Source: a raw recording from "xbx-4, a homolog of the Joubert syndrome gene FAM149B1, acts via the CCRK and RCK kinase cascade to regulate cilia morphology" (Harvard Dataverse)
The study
XBX-4 is the worm homolog of the Joubert syndrome protein FAM149B1. The authors filmed GFP-tagged XBX-4 in sensory cilia of live wild-type worms and dyf-18 mutants (DYF-18 is the worm CCRK kinase), to make kymographs and measure particle velocities.

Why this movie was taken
It is one of several wild-type recordings of the AWA olfactory neuron, whose cilia are in the head. The collection includes recordings used for kymographs and others filed as not moving or discarded; which group this one belongs to is not stated, so movement should not be assumed. Grey is XBX-4::GFP, expressed from a gpa-4-derived AWA promoter (promoter and tag order inferred from the file name); dendrites and tissue autofluorescence may also appear. Single plane, one channel (488 nm), 512 x 512 px, 0.133 µm per pixel; 306 frames, 0.262 s apart, 0 to 80.0 s, each the mean of 3 raw frames taken 87.5 ms apart. No stimulus is recorded; age, immobilisation and orientation are unknown. Smoothed, fixed contrast with gamma 0.6, bright spots may clip, no bleach correction. Probably motion-aligned: shifting black edges and whole-image jumps or rotations can be artefacts.

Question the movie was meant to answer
Where is XBX-4::GFP in wild-type AWA cilia, and does any of it move along them, and if so how fast?

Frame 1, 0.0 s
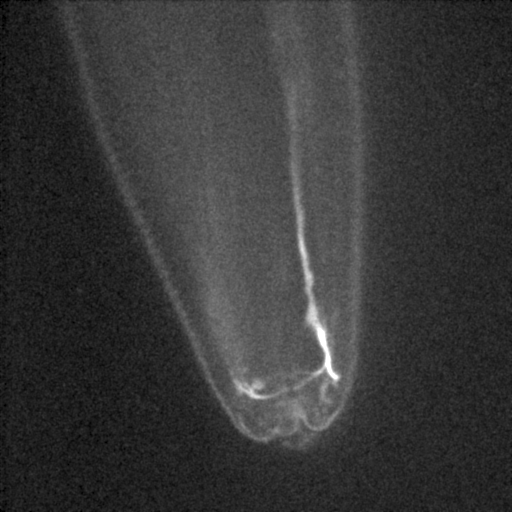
This is the head of a living worm, where an AWA olfactory neuron sends its dendrite forward to a sensory cilium near the nose. C. elegans has one AWA on each side. From other work, AWA detects volatile attractants such as diacetyl through the receptor ODR-10 on a branched ciliary membrane. Kinesin-2 motors carry intraflagellar transport (IFT) trains outward along ciliary microtubules, and dynein-2 returns them. The recording tests whether XBX-4 travels like such cargo, and how fast, or stays in place.

XBX-4::GFP already fills the distal dendrite, brightening toward a small swelling that is probably the dendritic ending and ciliary base. It is strongest in the next 5–6 µm, likely the proximal cilium, though this segment may be clipped. The cilium then appears to fork into a short, bright branch and a much fainter process, about 12 µm long, arching across the head to a brighter cluster. That arch could be a long branch of this cilium, but a hazy band leading to the cluster may be the partner AWA's out-of-focus dendrite, so ownership is uncertain. Faint cuticle and lip signal is probably autofluorescence. XBX-4 is thus present in both dendrite and cilium, but one frame cannot reveal movement.

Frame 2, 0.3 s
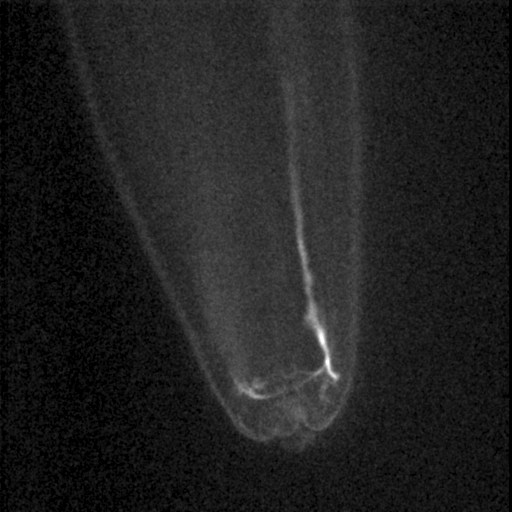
The XBX-4::GFP pattern in this AWA cilium holds its shape over a quarter of a second, and no particle can be followed along it. Cilium, tissue and even the empty surroundings of the worm all drop to about half their brightness or less, so illumination or exposure changed rather than XBX-4 leaving the cilium. In other worm cilia, IFT trains run at roughly 0.5–1.3 µm/s, so one would cover only about 0.1–0.35 µm here, too little to recognise in a single step.

With less saturation, the proximal cilium proves uneven: XBX-4 is densest about 3 µm beyond the dendritic swelling, just past the presumed ciliary base, and again near the fork, though this could reflect local thickness or protein bound in place. The arching process is joined by a second, fainter strand that diverges above it beyond the fork; a trace of it was already present a moment earlier under the haze, so it has not newly appeared. Two or more strands fit AWA's known branched cilium. Whether the far cluster belongs to the partner AWA remains unresolved.

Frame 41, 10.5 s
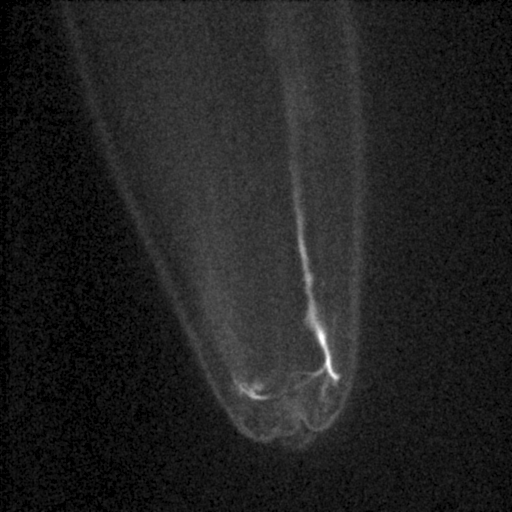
XBX-4::GFP keeps nearly the same overall distribution in this AWA neuron for ten seconds. The dense patch just beyond the presumed ciliary base and the bright region from the fork into the short branch both stay put. At typical worm IFT speeds, a train would cover 5–13 µm in this time, so these concentrations are not single trains in transit. They more likely mark retained XBX-4, a pool whose arrivals and departures balance, or simply thicker cilium. A small moving fraction may run past them: the 3 µm of ciliary stalk between the patch and the fork carries faint ripples that lean outward at roughly 0.8 µm/s, though this stretch alone is too short to separate them from noise.

The lower strand is broken near the middle of the head at 10.5 s, but it has been broken and whole by turns, changing within about a second and with no lasting trend. That is flicker at the edge of detection or slight focus shifts, not branch retraction. The gap therefore says little about whether two arbors meet or one branch spans the head.

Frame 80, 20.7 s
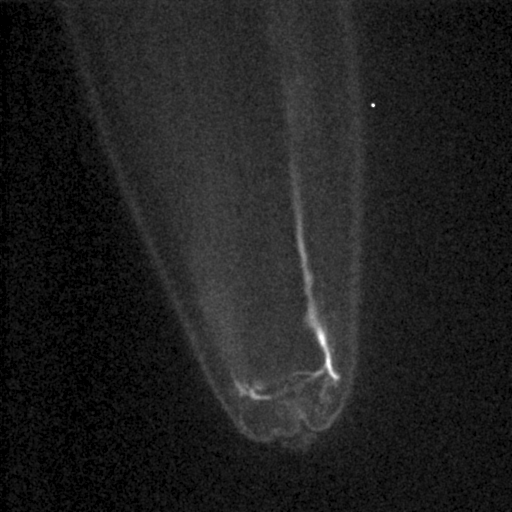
XBX-4::GFP now shows directed movement within its steady pattern. In the ciliary stalk between the dense patch and the fork, faint ripples a few percent above the local signal shift outward at about 0.7–0.9 µm/s, the pace of kinesin-2-driven IFT, while the patch, the narrower stretch before the fork and the short branch keep their places. The ripples overlap, so single trains are hard to count, and no inward stream stands out. In AWA, the IFT component OSM-6 has been seen moving in the primary stalk and only very rarely in the thin branches (PMC11593760), so XBX-4 probably rides the same trains here on top of a larger retained or balanced pool. A small bulge on the dendrite, about 5 µm behind the ciliary base, stays put and is probably a local thickening rather than a packet in transit. The isolated spot outside the worm, seen in one view only, is probably a detector artefact.

The upper strand becomes clearest near the end of this interval while the lower one is faint in mid-head. Branches at different depths passing through focus would explain this better than growth or retraction. The far cluster still tapers back toward the hazy band, which suits the partner AWA's cilium, although the two arbors may overlap.

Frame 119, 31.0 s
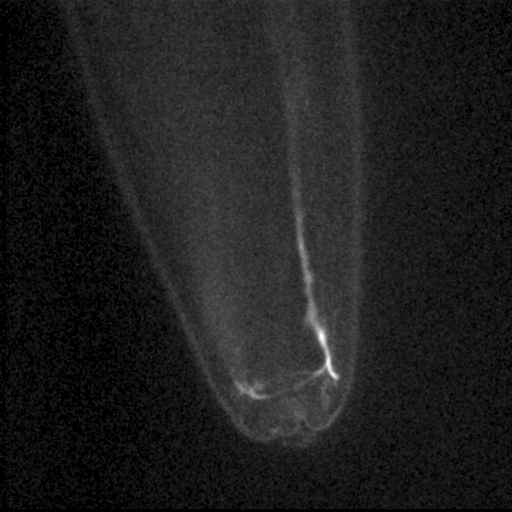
XBX-4::GFP continues to move outward along the AWA stalk at about 0.9 µm/s between the dense patch and the fork, while the overall pattern is unchanged after half a minute. The patch, the short branch and the small bulge on the dendrite all persist. Moving XBX-4 at this speed crosses that 3 µm stretch in three to four seconds, so the lasting bright regions must be either retained protein or a pool that traffic replenishes as fast as it drains. The cilium is slightly dimmer, but so are the cuticle and tissue, so bleaching or a small focus change is likelier than net loss of XBX-4.

The lower strand can be followed from the fork to mid-head and, more faintly, on toward the far cluster, while its upper neighbour has faded. The mid-head gap comes and goes from second to second without trend. This could be one long branch, or branches from both AWA cilia meeting or overlapping.

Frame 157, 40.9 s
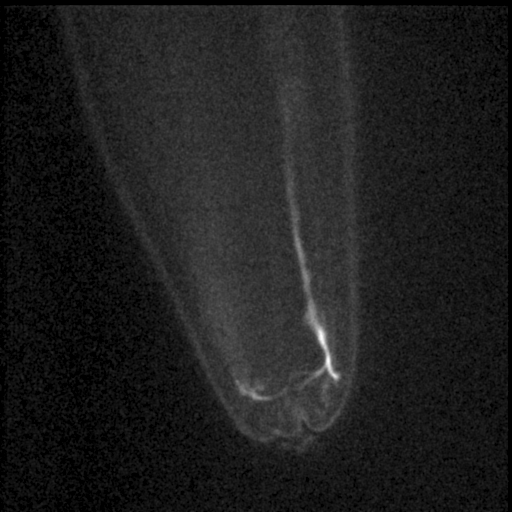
XBX-4::GFP moves outward most clearly so far in this AWA stalk. At about 32–35 s a brighter ripple leaves the distal edge of the dense patch and travels toward the fork at about 1 µm/s, and the stretch as a whole drifts outward at 0.8–0.9 µm/s, as expected for cargo on anterograde IFT trains. No comparable stream appears in the dendrite. The patch and fork themselves stay put, so the moving fraction is small. The short branch ends in a slightly distinct spot, but no ripple can be followed along the branch to it, so a bend or focus change explains it as well as arriving cargo.

Near 40–41 s the dendrite blurs and its small bulge becomes less distinct, without a matching spot travelling away. It is better read as a local thickening or bend seen at a changing angle than as a departing packet of XBX-4. The lip outlines change shape too, so the nose has probably tilted or flexed briefly. That tilt would also explain why the lower strand is broken in mid-head while its upper neighbour shows near the fork. Ownership of the far cluster remains unresolved.

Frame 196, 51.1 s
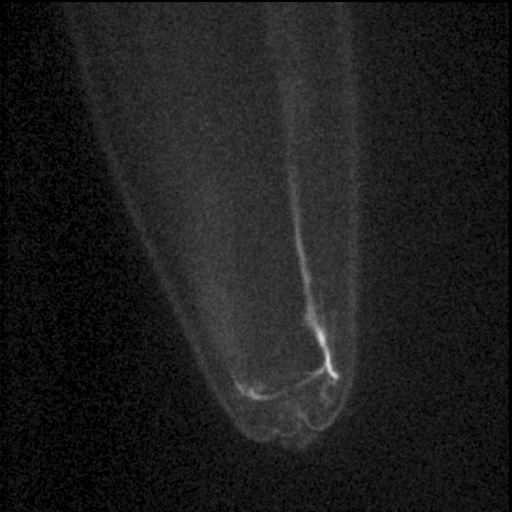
XBX-4::GFP keeps streaming outward through the AWA stalk at about 0.8 µm/s, between a patch and a fork that hold their positions. The patch beyond the presumed ciliary base loses about a fifth of its signal over this interval, while the short branch dims only slightly, the lower strand not at all and the tissue by a few percent. Loss graded along the neuron like this fits the proximal cilium drifting out of focus, with a little bleaching; a stream this weak and steady, with no gain farther out, does not look like the pool being exported.

The dendritic bulge behind the base is distinct again in the same place, which supports a fixed thickening or bend rather than departing cargo. The short branch's end spot no longer stands out, weakening the idea that cargo had accumulated there.

The lower strand reaches nearly to the far cluster while its upper neighbour is faint. Both have varied from second to second, which fits branches at different depths near the limit of focus and does not show whether the two AWA arbors join or merely overlap.

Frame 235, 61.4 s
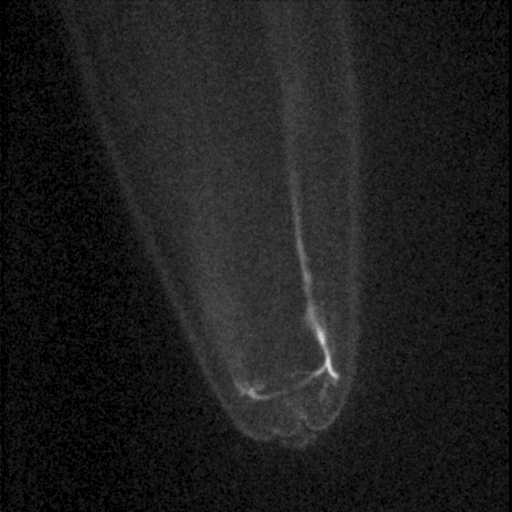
XBX-4::GFP moves outward along the AWA stalk at about 0.9 µm/s for another ten seconds, one of the clearest stretches of the stream, with a ripple leaving the patch near 52 s and running toward the fork. The dense patch, the fork, the short branch and the dendritic bulge all persist, and the patch now holds a nearly level brightness. Steady outward flow through an unchanging pool implies that XBX-4 is resupplied from the base or returned by a route too faint or diffuse to see here; no inward stream is resolved.

The upper strand shows again near the fork while the lower one remains traceable to the far cluster. Having both in view supports two branches at slightly different depths rather than one shifting strand. The far cluster still carries short prongs, which have been visible from the start and have become fainter since, so they are not new growth. Such a local arbor, beside the hazy band, modestly favours the partner AWA's branched cilium, but whether the two arbors touch or only overlap remains unclear.

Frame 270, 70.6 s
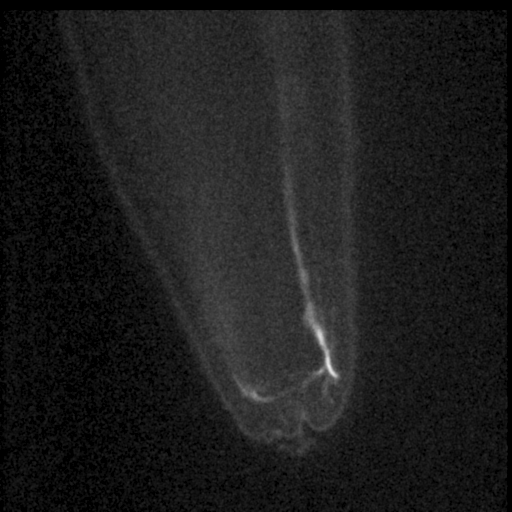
The worm's head flexes or tilts sharply at the end of this interval, while XBX-4::GFP keeps its overall distribution in the AWA neuron. Until about 68 s the stalk still hints at outward movement at about 0.9 µm/s, but too weakly here to be sure, as the proximal cilium is at its dimmest. Then, just after 70 s, the dendrite loses half its signal within a fraction of a second, far too fast for transport or bleaching. The lips separate by a deeper cleft and the body outline bends differently. A change of focus best explains why the upper strand is lost, the lower one fades in mid-head, and the dendritic bulge is less distinct, rather than branches retracting or XBX-4 leaving.

The far cluster loses its faint prongs and appears as one smooth, tapered process turning back toward the hazy band. That continuity modestly strengthens the case for the partner AWA's cilium, though the faint mid-head signal still cannot show whether the two arbors touch or overlap.

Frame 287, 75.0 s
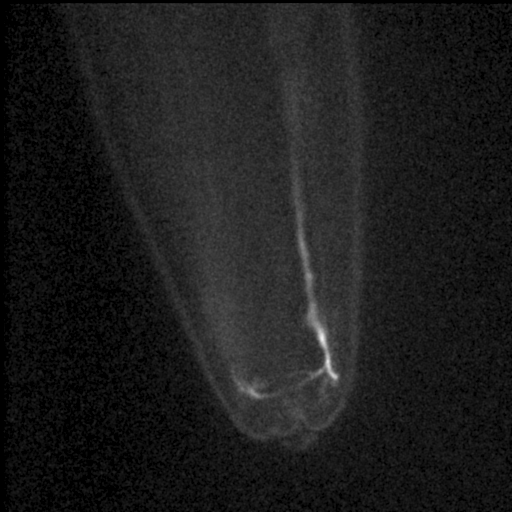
The head settles into a new tilt, bringing the AWA dendrite and proximal cilium back toward focus while XBX-4::GFP stays in its usual places. Within about a second of the flex the dendrite recovers and the dense patch becomes brighter than just before it, with no front advancing from base to fork, so this is refocusing rather than a burst of import. Too little undisturbed time remains in this interval to test for the outward stream, so its apparent absence here means nothing. The dendritic bulge sharpens again while staying about 5 µm behind the ciliary base, further support for a fixed thickening or bend.

The short branch hardly changes; it looks weaker only relative to the brightened patch, and no retrograde transport needs to be invoked.

The far cluster begins to regain its prongs within a second or two, and the upper strand returns near the fork as the lip cleft changes shape. That is too fast for growth, so the smooth process at 70.6 s was probably the same branched arbor at another focus. Its ownership remains unresolved.

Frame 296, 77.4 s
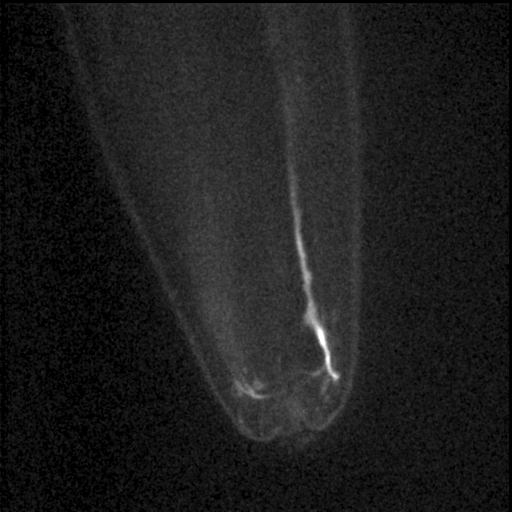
The head is probably rolling or flexing again, carrying different parts of the AWA cilia through focus while XBX-4::GFP stays in place. Between about 75.5 and 77 s the dendrite nearly doubles in signal and the dense patch gains about 40%. The dendrite, the swelling and the patch rise within about half a second of one another, with no order from base to fork; import at the stalk's own outward speed of about 0.8 µm/s would take several seconds to cover that distance. Refocusing is therefore likelier. The dendrite and patch end brighter than in the opening seconds, while the tissue does not recover, so slow defocus caused much of their earlier dimming and bleaching only part.

The lower strand does the opposite: it loses about a third of its signal near the fork and breaks up in mid-head, leaving a short stub, as the lip outlines change. The far cluster's prongs brighten and separate again, while its main process is about as bright as before but no longer runs on into the strand. Opposite changes in the stalk and strand fit a tilt across the head better than simultaneous growth and retraction, but still do not settle who owns the cluster.

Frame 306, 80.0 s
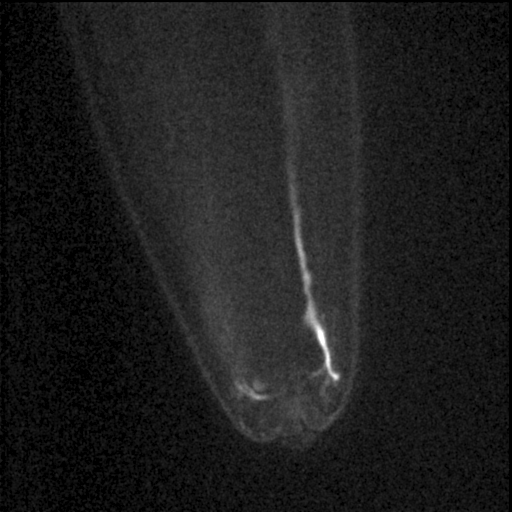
XBX-4::GFP ends the recording where it began, spread through this AWA dendrite and concentrated in the proximal cilium. Over these 2.6 s the dense patch beyond the presumed ciliary base, the dendritic bulge and the short branch's tip all stay put. The interval is too short, and the patch too near saturation, to follow the faint outward stream.

The lower strand stays a stub by the fork, with only a trace beyond it that hovers at the noise, while the far cluster's main process brightens slightly. The tilt has evidently held, which fits branches lying out of focus rather than retraction, and leaves the cluster's ownership open.

Across the undisturbed first 68 s, XBX-4 moves outward in the stalk between the patch and the fork at about 0.8 µm/s, as IFT cargo would, on top of a much larger pool that is retained or exchanged locally. No such stream is found in the dendrite, the short branch or the fine strands. Inward movement is not resolved, and faint or irregular traffic could still be hidden.

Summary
AWA extends a dendrite to the nose, where a cilium provides the membrane for odour detection. From other work, kinesin-2 and dynein-2 carry IFT cargo along ciliary microtubules. Here XBX-4::GFP fills the distal dendrite and is strongest in the proximal cilium, with a dense patch just beyond the presumed ciliary base and a bright short branch past the fork (0.0 s). These features and a small dendritic bulge about 5 µm behind the base stayed in place through 80.0 s, which fits a retained pool or one whose arrivals and departures balance. Within that pool, a small fraction moved outward along the stalk between patch and fork at about 0.8 µm/s, most clearly between about 10 and 61 s. The whole field dimmed at 0.3 s because illumination or exposure changed. Later the dendrite and patch dimmed far more than the short branch, then rebounded in two steps after head flexes near 70 and 76 s, so slow defocus explains much of that loss and bleaching only part. Fine strands across the head flickered without trend until about 70 s, then faded as the head tilted. The far cluster is probably the partner AWA's cilium, but its ownership remains unproven.

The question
The movie answers this largely. Location: XBX-4::GFP occupies the distal dendrite and cilium, is densest in the proximal segment and short branch, and is weaker in the fine strands (0.0, 51.1, 80.0 s). Movement: yes, in part. Frame by frame over the first 68 s, the 3 µm of stalk between patch and fork carries ripples of a few percent moving outward at 0.8 µm/s (range from resampling 0.75–0.85). This is an average over overlapping ripples; one of the clearest single ones ran at about 1 µm/s at 32–35 s. The dendrite, the short branch and the fine strands show no such stream, although trains about 10% brighter than their surroundings, arriving every few seconds, would have been found in the dendrite, short branch and lower strand. Inward movement is not resolved. Intervals after 70 s are too short and disturbed to test. One worm was measured.

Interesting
1. Outward movement is confined to the stalk (about 10–61 s). In AWA the IFT component OSM-6 also moves in the primary stalk and only very rarely in the thin branches (PMC11593760), so XBX-4 probably rides IFT trains. I am fairly confident of the direction and speed, less of the carrier. Imaging XBX-4 together with OSM-6, and blocking the kinesin-2 motors acutely, would test it.

2. XBX-4 is uneven within the proximal cilium, with its densest patch about 3 µm beyond the dendritic swelling (0.3, 20.7, 80.0 s). It could be bound there, queuing for transport, or the cilium may simply be thicker. The pattern is fairly certain, its cause is not. Co-imaging a membrane or cytosolic marker and a transition-zone marker would separate these, and FRAP would measure exchange.

3. Fine strands reach at times almost from the fork to the far cluster (51.1, 61.4 s). Branches of the two AWA cilia may meet or overlap, or one cilium may extend a long branch. My confidence is low. Labelling left and right AWA differently, with volume imaging or electron microscopy, would decide ownership and contact.

